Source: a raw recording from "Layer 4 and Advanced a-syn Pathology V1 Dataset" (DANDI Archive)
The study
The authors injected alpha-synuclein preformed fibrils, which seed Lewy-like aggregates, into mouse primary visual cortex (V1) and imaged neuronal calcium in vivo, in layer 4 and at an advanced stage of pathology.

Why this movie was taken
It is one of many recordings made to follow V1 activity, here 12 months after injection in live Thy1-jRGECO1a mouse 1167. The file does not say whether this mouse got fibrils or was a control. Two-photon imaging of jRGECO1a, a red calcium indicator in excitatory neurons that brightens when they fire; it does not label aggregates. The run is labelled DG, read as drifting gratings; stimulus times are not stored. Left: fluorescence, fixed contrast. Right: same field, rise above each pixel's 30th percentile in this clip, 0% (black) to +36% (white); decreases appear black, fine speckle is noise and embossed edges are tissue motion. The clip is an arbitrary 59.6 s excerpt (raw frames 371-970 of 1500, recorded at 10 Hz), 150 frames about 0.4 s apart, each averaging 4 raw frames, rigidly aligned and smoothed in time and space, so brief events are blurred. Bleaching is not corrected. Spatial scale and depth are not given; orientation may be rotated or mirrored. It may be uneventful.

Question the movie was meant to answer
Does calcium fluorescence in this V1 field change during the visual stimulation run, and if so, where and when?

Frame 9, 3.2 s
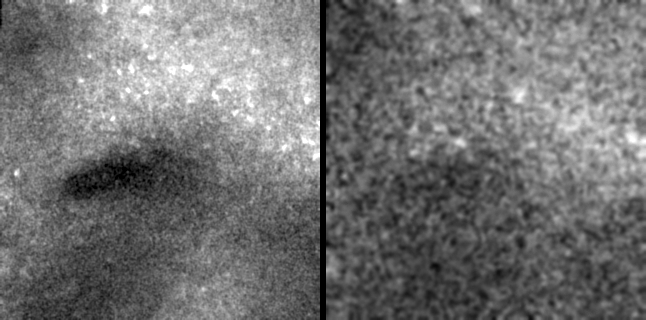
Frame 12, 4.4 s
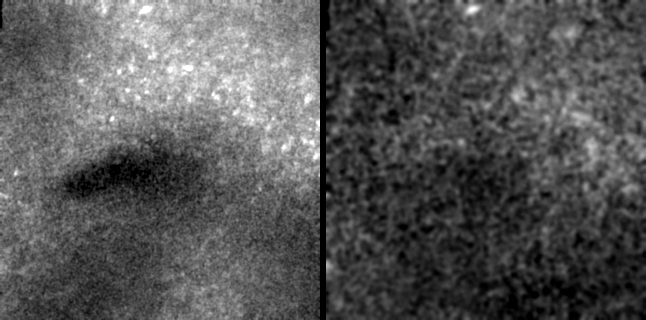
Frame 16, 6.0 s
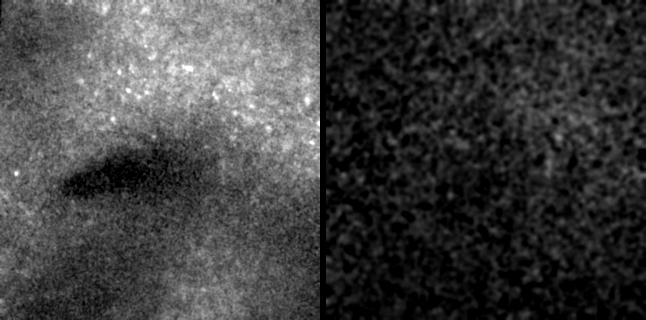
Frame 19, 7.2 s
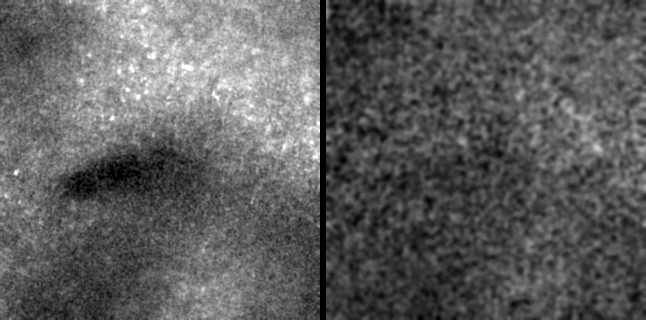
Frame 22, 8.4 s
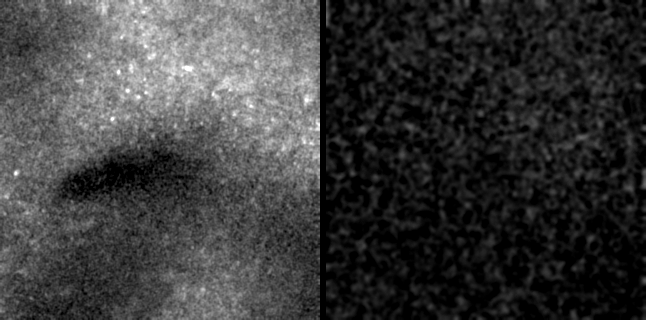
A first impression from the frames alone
The same local group brightens about 48 s apart, possibly because a grating sequence repeats every 12 cycles. Seen: two compact elements stand out at 4.4-4.8 s, while the surrounding neuropil is falling. Elements at closely matching places stand out again at 50.8-52.4 s and outlast the plateau. The same flank is also the brightest region at 3.2 s and at 50.8 s, and few intervening cycles favour it as strongly. Inference: with a cycle near 4 s, a 48 s return is 12 cycles, which could be one preferred grating direction coming round again, and slow decay would mark locally strong or sustained firing. Against this: there are only two occurrences, the order may be randomised, and the first active element of 0.0-3.2 s does not clearly return at 48-51 s. A chance coincidence or a recurring depth shift remains possible.

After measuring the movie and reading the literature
Same patch brightens twice; 12-step loop unsupported
A patch of mouse visual cortex brightened twice about 46-48 seconds apart, but two occurrences cannot show a cycle, the suggested 12-step stimulus repeat found no support in any of four recordings, and two other mice instead repeat their response pattern every 8 four-second cycles.

The decisive tests could not be run: there is no stimulus log, and the predicted third event lies outside the decoded clip. What follows is indirect.

Seen: this field of visual cortex follows a roughly 4 s rhythm. On top of it, neuropil beside the vessel shadow brightens more than the rest of the field twice, at about 3-5 s and 49-52 s, its two largest excursions. Three compact spots are bright both times, and the fine texture at 3.6 s resembles that at 51.6 s even after movement- and focus-like patterns are removed. Each spot is faint, and the pair was picked because it matched.

It is less special than described. One spot is as bright at 12 and 24 s. The spots of the second episode were most active earlier at 14-17 s, not 4 s. The match is high in 6 of 9 separate parts of the field, although it is the best match in only 2. The flank as a whole returns after 46 s, about eleven and a half cycles.

The proposed 12-grating loop has no significant support in 4 of 4 grating movies. In the main clip an excess at 12 cycles (36 spots against 19 expected) has corrected p=0.53, and 28 of the 36 come from one cycle pair. In 2 of 3 other grating movies, mice 1127 and 1232, spots instead have their two strongest responses 8 cycles apart: 305 against 119 expected and 241 against 101, corrected p=0.002 and 0.001, in both halves of the field and from every starting cycle. The mouse 1232 result is not significant at the strictest threshold. A fixed order of eight gratings is an inference. Neither movie of mouse 1167 shows it significantly, so applying that clock here assumes a shared protocol.

What made the two episodes alike is unresolved. My leading account, that strong activity re-engaged the same neuropil, is tentative (about 0.40). Evidence against it: other global peaks as large, at 23 and 35 s, do not show the pattern, and the match hardly tracks amplitude (r=0.04). Arousal or running is untested. Chance with selection is the main rival (0.25); axial motion is not excluded, since a focus-like term rose in both episodes. The short excerpt itself permits only two occurrences of a 48 s interval; averaging and smoothing could not create one.

The nearest paper opened, PMC5519560, already describes reliable, coherent, state-dependent neuropil responses to gratings in mouse V1; eight-direction gratings were used in the paper introducing the mouse line (PMC6181368). No source paper was found. Nothing biological is left as new, and nothing bears on synuclein, since this animal's treatment is unknown.

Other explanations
1) Fixed sequence of 12 gratings, about 0.07. For: A and C peaks 48 s apart, global r=0.77, lag 12 in main 36 sites against 19 expected, uncorrected p=0.06. Against: corrected p=0.53, and 28 of the 36 sites come from one of only two cycle pairs; 8-cycle clock elsewhere; flank lag 46 s.
2) Eight-grating sequence in which a stimulus 11-12 cycles on drives the same axis, about 0.13. For: responsive sites in mouse 1127 correlate at lag 11 (0.198). Against: lag 12 there is -0.18, and main should also match near 36 s, where it reaches only 0.06.
3) Chance plus selection of the best-looking pair, about 0.25. For: two events; tiles of spontaneous movies give best-pair z of 3-5 too; the event pair is not the best pair in 7 of 9 tiles. Against: 6 of 9 tiles at or above the 97.8th percentile, though tiles share frames and are not independent tests.
4) Axial or lateral motion, about 0.12. For: the Laplacian (focus) term is raised in both events; axial motion is not measured. Against: match survives regression; flank ratio against residual shift r=0.00 and 0.03; border proxies unremarkable.

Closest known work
Nearest opened: PMC5519560 (passages): L2/3 mouse V1 neuropil responds reliably to moving gratings, is coherent over at least 200 um, depends on brain state and discriminates gratings. Same: stimulus-driven neuropil with shared fluctuations. Differs: OGB/GCaMP6s, pseudo-random order, no synuclein. PMC6181368 (passages): Thy1-jRGECO1a V1 responses to gratings in 8 directions. Same: indicator, count of 8. Differs: anaesthetised, cell bodies, no fibrils. PMC8643497 (passages): striatal PFF seeding raises spontaneous and whisking-related activity and synchrony in S1; no gratings. PMC11785254 (opened, no match for V1/grating terms). PMC5030095 (abstract only): locomotion increases V1 pyramidal visual responses. Left as new: nothing biological; only the apparent 8-cycle order in two recordings, a property of the stimulus.

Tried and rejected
Frame-pair correlation by lag: drift gives broad mid-lag bumps, so no period was read from it. Cycle-pattern correlation with simple permutation: lag 8 significant in grating movies but also p=0.01 in a spontaneous movie. Residual test after a cubic in lag: missed the 8-cycle repeat even in 1127 and 1232, so underpowered. Site-wise two-strongest-cycle lags worked in two mice. In main, lag 8 is 94/56 (uncorrected p=0.003, corrected 0.089), and the spontaneous movie of the same mouse is similar (118/68, corrected 0.097), so no 8-cycle claim for mouse 1167. The cycle-order shuffle ignores slow drift and sites are spatially correlated, so p values are approximate. My first account, that simple size of the two episodes explains the match, was weakened by a check. Processing: the 4-frame averaging and 1-2-1 smoothing blur over about 1 s and cannot make a 32 or 48 s interval, but make brief responses look sustained; right-panel baseline and uncorrected bleaching make early events look brighter (I used detrended left-panel data); the 59.6 s excerpt limits a 48 s return to two occurrences and so could create an apparent pair.

